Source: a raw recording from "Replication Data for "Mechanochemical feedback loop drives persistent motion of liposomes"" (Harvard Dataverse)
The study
A cell-free reconstitution. Purified E. coli MinD (an ATPase that binds membranes with ATP) and MinE (which stimulates MinD's ATP hydrolysis and release) are combined with cell-sized liposomes on a negatively charged supported lipid bilayer. Paper defaults are 2.5 µM MinD, 5 µM MinE-His (20% Atto488-labelled) and 2.5 mM Mg-ATP; whether this run used exactly these is not stated.

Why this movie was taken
It is one of many recordings varying buffer salts, lipid phase separation and MinE's tag position, many cropped around single liposomes. Here liposomes are phase-separated (DOPC/DOPG/DSPC/cholesterol), with His-tagged MinE, 0 mM MgCl2 and 100 mM KCl. Panels, left to right: MinE (green), lipid dye (red), merge; identities are inferred. The dye labels the disordered phase, so ordered domains are dark; by the paper's default, both bilayer and liposomes carry dye. MinD is not shown. Confocal, seen from above; plane or projection unknown, so height cannot be judged. 50 frames, 100 s apart, stamped 00:00:00 to 01:21:40; time of protein addition unknown. Scale bar 5 µm (about 0.060 µm/pixel, enlarged 3x). Authors' rendered AVI, gamma 0.85. Not selected for its content; may be uneventful.

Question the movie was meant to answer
In this buffer, how are the MinE and lipid signals distributed around a phase-separated liposome and the surrounding bilayer, and what, if anything, changes over time?

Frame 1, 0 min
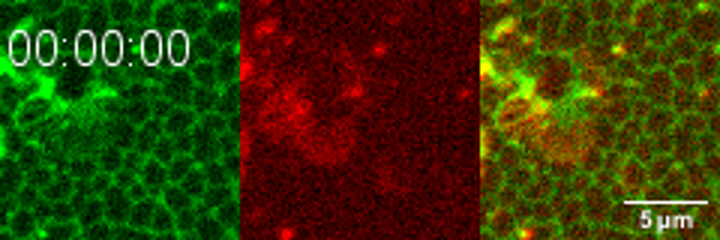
The system is a minimal Min oscillator on two opposing membranes, a supported bilayer and a cell-sized liposome. MinD binds anionic lipid in its ATP form and recruits more MinD and MinE. MinE stimulates ATP hydrolysis, both proteins leave, and MinD must exchange its nucleotide before rebinding. In other reconstitutions, this cycle yields travelling waves or, with some MinE variants, nearly stationary meshes and spots in which both proteins still exchange (PMC6803595). The liposome offers two substrates: a dye-labelled disordered phase that should hold most of the DOPG, and a dark, DSPC/cholesterol-rich ordered phase that MinD probably binds poorly. The experiment asks how the proteins arrange themselves over both membranes and whether their ATP-driven cycling changes the liposome.

The proteins have already self-organised: MinE outlines compartments roughly 1–2 µm wide across the bilayer. MinD is not shown and need not peak in the same walls, because the two maxima are offset in such patterns (PMC6803595). The mesh gives way to diffuse MinE beneath or on an irregular, lipid-rich patch a few micrometres across, probably the liposome. A rounded area beside it is poor in MinE and has less dye than the patch, and a faint arc of dye continues from the patch around its flank. It could be an ordered domain, although an out-of-focus or protein-shielded region would look similar. MinE is most concentrated along that area's flanks, partly overlapping lipid, so it may be enriched on liposome membrane or in stacked membranes there. One frame cannot show whether the mesh is static.

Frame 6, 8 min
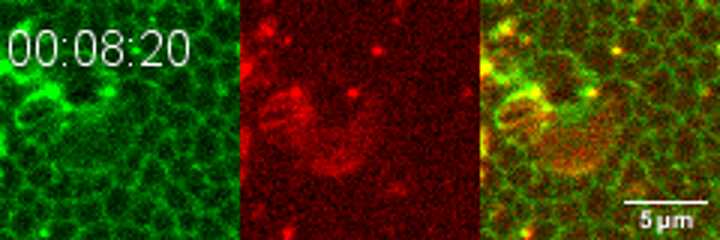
The liposome's visible membrane is shifting over the bilayer, advancing away from the dye-poor area while it withdraws from that area's far side; the Min mesh beyond keeps compartments of similar size. The disordered-phase dye, patchy at first, fills out into a crescent. One flank of it advances by about 1 µm in the first five minutes, and the edge facing away from the dye-poor area gains a similar distance more gradually over eight. Meanwhile the faint dye arc around the area's far side fades by five minutes, and a thin MinE arc becomes clearer there, perhaps marking a former contact edge. The crescent still fits one phase-separated liposome with an ordered domain, but the dye-poor circle does not move with the advancing membrane, so it may belong to the bilayer or to a neighbour.

Within the dye-covered footprint, MinE stays diffuse at roughly unchanged strength and the mesh becomes indistinct as the membrane arrives, so the contact probably limits protein access or disrupts the Min cycle there. Sliding could explain the shift, as could membrane rotation or a focus change; Min-driven force is not shown. Beside the crescent, an oval MinE rim with partly matching lipid may be a smaller attached vesicle. The persistent mesh suggests a quasi-stationary pattern, but 100 s sampling would miss fast protein turnover.

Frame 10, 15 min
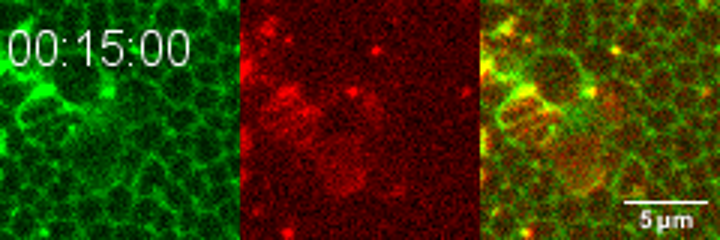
The liposome is now reshaping asymmetrically rather than simply spreading. Its disordered-phase membrane shifts about 1 µm farther from the dye-poor domain while narrowing, so the broad crescent becomes a rounded lobe, and by 15 min a faint second lipid patch lies beside the domain. The edge farthest from the domain has now advanced about 2 µm in all, while the domain itself has stayed in place, which fits a liposome sliding or leaning away from it. Neighbouring lipid puncta stay in place, which argues against stage drift, though local tilt or a change in membrane height remains possible.

MinE mesh becomes clearer along the flank the lipid has left, suggesting that the Min cycle recovers there once contact loosens. Under the lobe MinE stays diffuse. The MinE arc around the dye-poor domain becomes a more continuous rim, consistent with a boundary where protein is enriched.

Uneven adhesion or membrane tension could produce this shape change, and Min binding and release may bias it, but no ATP-free control is visible here. The smaller oval on the flank also widens its MinE outline and still carries lipid streaks, perhaps folds.

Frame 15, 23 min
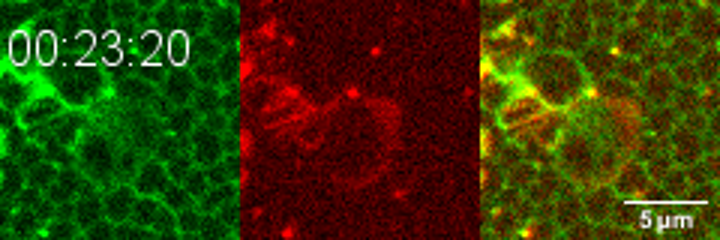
The liposome's disordered-phase membrane is redistributing from a filled lobe to the edge of a rounded footprint about 5 µm across. The lobe hollows out from about 18 min, and by 23 min the dye is strongest along the flank away from the striped oval, whose edge has advanced about 1 µm since 15 min. An ordered domain turning toward the bilayer, or lipid mixing along the membrane, could do this. A change in membrane height that turns a cap into a ring is equally possible, although the surrounding mesh stays sharp.

Diffuse MinE strengthens in part of the dye-poor interior, while a MinE-poor spot opens elsewhere inside it, where dye has just been lost. MinE therefore does not simply follow the disordered phase, though some may lie on the bilayer beneath.

The persistent MinE-rimmed circle now sits outside the dye ring and has not moved with it. It is therefore unlikely to be an ordered domain carried by this liposome; it may be a neighbouring structure, or bilayer from which the liposome has slid away.

The oval transiently shows a thin lipid loop, clearest at 20 min and smaller by 23 min, suggesting flexible excess membrane. The mesh locally rearranges near the footprint, so it is only quasi-stationary.

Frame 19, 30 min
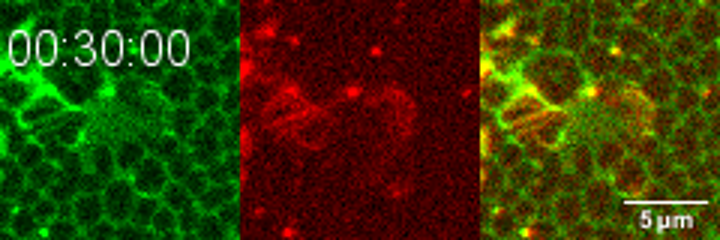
The liposome appears to withdraw from about half its footprint, and the Min pattern reclaims the bilayer it leaves. The dye arc on the withdrawing side is largely lost by 25 min, but the MinE-poor spot there persists to about 27 min. Mesh compartments of ordinary size then fill the area by 30 min. This recovery suggests that membrane proximity, rather than bilayer damage, had suppressed the pattern, with free MinD and MinE re-entering as the gap opened.

The remaining disordered-phase membrane gathers into a patch, then becomes a crescent whose outer edge lies about 1 µm farther out, with faint MinE along it. Diffuse MinE persists on the dye-poor side, perhaps on bilayer beneath an ordered domain. The 23-min ring was therefore transient. Rolling or uneven detachment fits this one-sided shift better than uniform lifting, but height remains unknown and Min-driven force untested.

The neighbouring oval's lipid loop fades, then returns within its MinE outline, consistent with flexible membrane.

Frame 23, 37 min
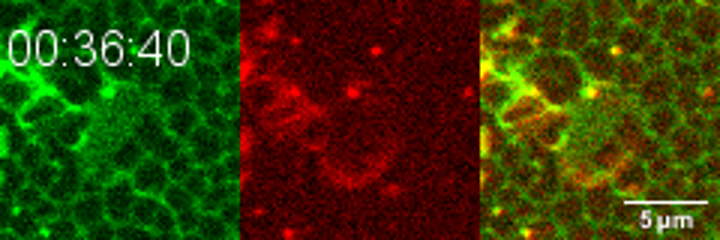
The liposome's disordered phase is probably being carried around as the vesicle turns, rather than simply spreading. Between 30 and 33 min its crescent shifts around the edge and then fades. As it fades, a second patch emerges on the roughly opposite flank and becomes a crescent by 37 min, shifting in the same rotational sense. Rolling or tilting could bring different disordered areas near the bilayer, with a dye-poor, possibly ordered region between them. Lateral domain movement or a height change could also contribute, but stationary puncta argue against stage drift.

My 30-min withdrawal was therefore at least partly reversible, because disordered membrane has returned to that side.

MinE brightens into a rim along the first crescent, strongest at about 33 min near its receding end, and weakens as the dye leaves, so some MinE probably sits on or against the liposome's moving edge. Diffuse MinE persists mainly over the dye-poor interior, while the Min mesh recovers where the first crescent fades. Mesh is still partly visible beneath the new crescent, so lipid overlap alone does not abolish the pattern; the membrane gap may matter more. Uneven Min attachment could bias this turning, but thermal motion remains possible.

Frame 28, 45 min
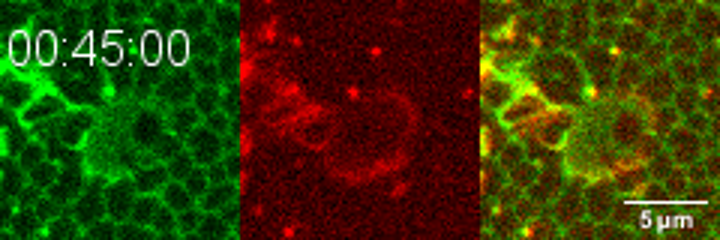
The liposome is again showing disordered membrane around most of its edge near the bilayer, as that phase continues to shift around it. The crescent first fades on the side nearest the oval and strengthens farther round. A faint arc then appears at 43 min and nearly closes a ring about 5.5 µm across by 45 min. Rolling could carry disordered membrane into view this way, but flattening or a height change would also fit the ring. A similar ring formed at 23 min, so that state is recurrent rather than a one-off.

Diffuse MinE strengthens and spreads toward the crescent, replacing mesh that was still visible there at 37 min. From 43 min MinE also forms a bright edge at the oval-side end of the crescent, where dye is weaker, so it may gather near the limit of the disordered phase. The lost mesh supports a narrowing gap that couples or disrupts the Min patterns, though MinE on the liposome itself could contribute. One MinE-poor spot stands out from about 40 min and darkens as its surroundings fill. It occupies the place of a mesh compartment already open when the mesh reached there, so it is probably a surviving compartment rather than a lipid domain; the dye does not outline it. Beyond the footprint, the mesh remains quasi-stationary.

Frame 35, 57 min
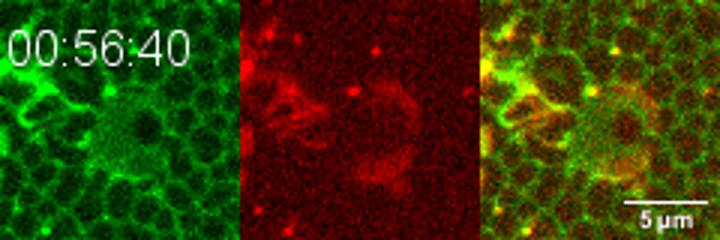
The liposome keeps redistributing its disordered phase around the edge, probably by rolling or by domain movement within its membrane. The crescent retreats from the flank nearest the oval and gathers into a patch farther round by 53 min. Meanwhile the opposite arc strengthens and by 52–53 min reaches the stationary punctum, in the same sense as between 37 and 45 min. By 57 min both have slipped back: the arc has left the punctum and the patch reaches toward the oval again, so simple steady rotation does not fit. The paired slip fits rocking or tilting of the whole liposome.

MinE forms a bright rim at the oval-side end of the crescent and travels with it, shifting roughly 1 µm around the edge from 47 to 55 min. That co-movement suggests this MinE is on the liposome, or is set by its nearby edge, rather than fixed on the bilayer. Diffuse MinE persists across the dye-poor interior and extends beneath the patch, while mesh borders sharpen where the crescent retreated, again suggesting that local membrane spacing shapes the Min pattern. The MinE-poor spot stays fixed as the dye moves, supporting a trapped pattern on the bilayer over a domain carried by the liposome.

The oval's lipid loop shrinks to a short arc. Whether Min cycling drives any of this motion remains untested.

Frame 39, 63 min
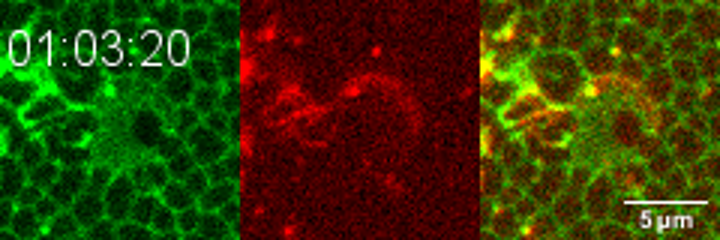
The liposome again carries its disordered phase around the edge, in the same rotational sense as before. The arc lengthens and by 60 min reaches the fixed punctum, passing just outside it by 62 min. Meanwhile the opposite patch thins into an edge and is nearly gone by 63 min. The paired advance and loss fit rolling or tilting, which would swap the membrane lying near the bilayer, although lateral domain movement or a height change remains possible. The 57-min shortening of this arc was therefore only a brief interruption.

The MinE rim at the oval-side end of the departing patch moves farther round with it, by about 1 µm between 57 and 60 min, then weakens sharply by 62 min as the lipid goes. A rim that moves and disappears with this membrane is better explained by MinE on, or trapped against, the liposome than by a fixed bilayer border. Mesh borders replace it there, consistent with Min patterns recovering as the membrane gap opens. Diffuse MinE and the MinE-poor spot persist in the dye-poor interior, so both probably reflect conditions at the bilayer.

The oval's lipid loop widens at 60 min, then reduces to a short arc, supporting flexible excess membrane. Whether Min binding or thermal motion powers the turning remains unresolved.

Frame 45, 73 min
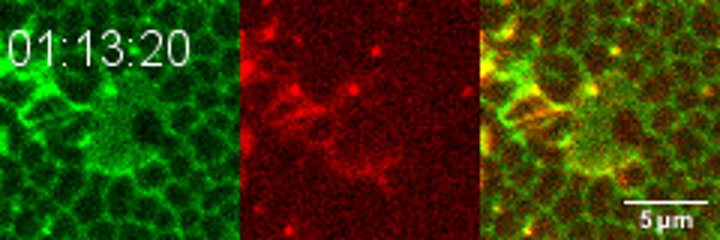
The liposome continues to turn its disordered phase around the edge in the same sense, now completing another handover between flanks. The arc by the fixed punctum holds its strength to about 70 min while its trailing end shortens from about 67 min, and it is almost gone by 73 min. A new patch appears on the opposite flank, next to the oval, by 70 min and lengthens into a crescent extending away from the oval. This repeats the 33–37 min exchange, strengthening the case for rolling or tilting that brings separate disordered areas near the bilayer in turn. Lateral domain movement remains possible. By 73 min a weak band of dye also joins the oval to the punctum.

MinE follows the departing arc as a rim. It brightens first at the receding end, at 65–68 min, and then forms a thin smooth line along what remains at 70–72 min before weakening as the lipid leaves. Under the arriving crescent, diffuse MinE replaces mesh and ends in a smooth, brightening edge, so that membrane probably comes close enough to disrupt or couple the patterns. The MinE-poor spot stays put, again favouring a feature held at the bilayer. The turning has kept mostly to one sense since 33 min, but it slipped back briefly at 57 min, and one liposome cannot separate a Min-driven bias from slow thermal wandering.

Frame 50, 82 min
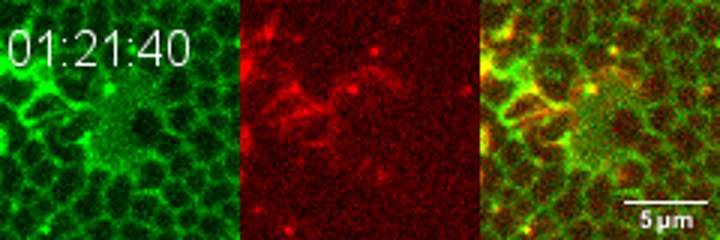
The liposome hands its disordered phase between flanks once more, now turning the opposite way. The crescent opposite the fixed punctum holds until about 77 min, then loses its far end first by 78 min; its oval-side end lasts to 80 min and little remains by 82 min. Meanwhile a new arc, joined to the oval, passes the punctum from 75 min and lengthens around the far edge. One crescent retreats toward the oval while the other advances from it, so both move in the same reversed sense. Reversible rocking or tilting now fits better than steady rolling, though domain movement remains possible. Softer mesh around 77 min suggests a focus change may exaggerate the near-ring then.

MinE again forms a smooth rim on the outgoing crescent, strong at 77–78 min. It draws back toward the oval with the crescent by 80–82 min, and mesh borders return at the end it leaves. The incoming arc has diffuse MinE but no comparable rim, so MinE does not simply track disordered lipid; membrane spacing or the position of the phase boundary probably matters. The MinE-poor spot remains.

Over the movie, the bilayer mesh stays quasi-stationary while the liposome's lipid repeatedly redistributes. Without an ATP-free comparison, Min-driven motion remains unproven.

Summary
MinD binds anionic lipid with ATP, and MinE stimulates its hydrolysis and release; this cycling organises both proteins across the membrane. By 0 min, MinE already formed a mesh of compartments 1–2 µm wide on the bilayer, and away from the liposome it changed only slowly to 82 min. MinD was not imaged.

At the liposome, the mesh was largely replaced by diffuse MinE, while the disordered lipid kept moving. Over the first 30 min the visible outline shifted 2–3 µm away from a fixed, MinE-rimmed circle, forming a near-ring at 23 min. The lipid then stayed within one footprint and exchanged between flanks at 33–37, 60–63, 68–73 and 77–82 min, with a near-ring around 45 min. It turned mostly in one sense from 33 to 73 min, slipped back briefly at 57 min and reversed after 73 min. Rocking, tilting or rolling fits best, with domain movement or height change possible. Mesh returned where lipid withdrew, notably at 25–30 min, so the bilayer there remained competent. A neighbouring oval kept its MinE outline while its lipid folds or loops changed.

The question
The movie answers partly. MinE forms a mesh on the open bilayer, becomes diffuse over the liposome's dye-poor interior, and is strongest along neighbouring, probably stacked membranes. Disordered lipid lies mainly in edge crescents or rings. A smooth MinE rim joins some of these, at about 33, 43–60, 65–72 and 73–80 min. The rim often lies toward one end of the crescent and moves with it, while other dye arcs lack it. MinE therefore does not simply follow the disordered phase, and the moving rim probably belongs to the liposome's edge.

Over time, lipid position changes repeatedly and mesh is lost or restored locally. The frames cannot separate diffuse MinE on the liposome from MinE on the bilayer, confirm that the dye-poor interior is ordered, or attribute the motion to Min cycling. A side-view recording of another liposome in the same buffer shows a rounded vesicle whose dye-covered part shifts from one side to the other, which supports reorientation here.

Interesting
1. Close membrane contact may suppress Min patterning reversibly, by restricting protein exchange or coupling two membranes. In companion recordings at 150 mM KCl, MinD is depleted beneath liposomes where diffuse MinE remains. Microchambers only 2–6 µm high still support Min patterns, and low height couples the two membranes (PMC8175580), so suppression here may need a much narrower gap. The association is fairly clear, but the cause is uncertain. Interference-based gap measurement, labelled MinD and FRAP inside and outside the contact would test it.

2. The liposome's lipid moves between flanks and can reverse, while neighbouring puncta stay put. Asymmetric Min binding might rock a tethered liposome; thermal motion could also do so. Elsewhere, Min oscillations spread flat vesicles, yet earlier free-standing vesicles on bilayers showed no mechanical effect (PMC7986748). I am moderately confident of reorientation and unsure of its power source. Fast 3D tracking of a membrane landmark, with and without ATP or with hydrolysis-deficient MinD, would separate these.

3. A MinE-poor spot about the size of a mesh compartment persists from about 40 to 82 min inside the diffuse zone, fixed to within a few tenths of a micrometre as lipid moves around it. A mesh compartment was already open at that place by 33–35 min, so it is probably a Min pattern pinned on the bilayer, though a membrane defect or local gap is possible; confidence is moderate. Imaging MinD and bilayer lipid there, then removing the liposome, would show whether the spot outlasts contact.

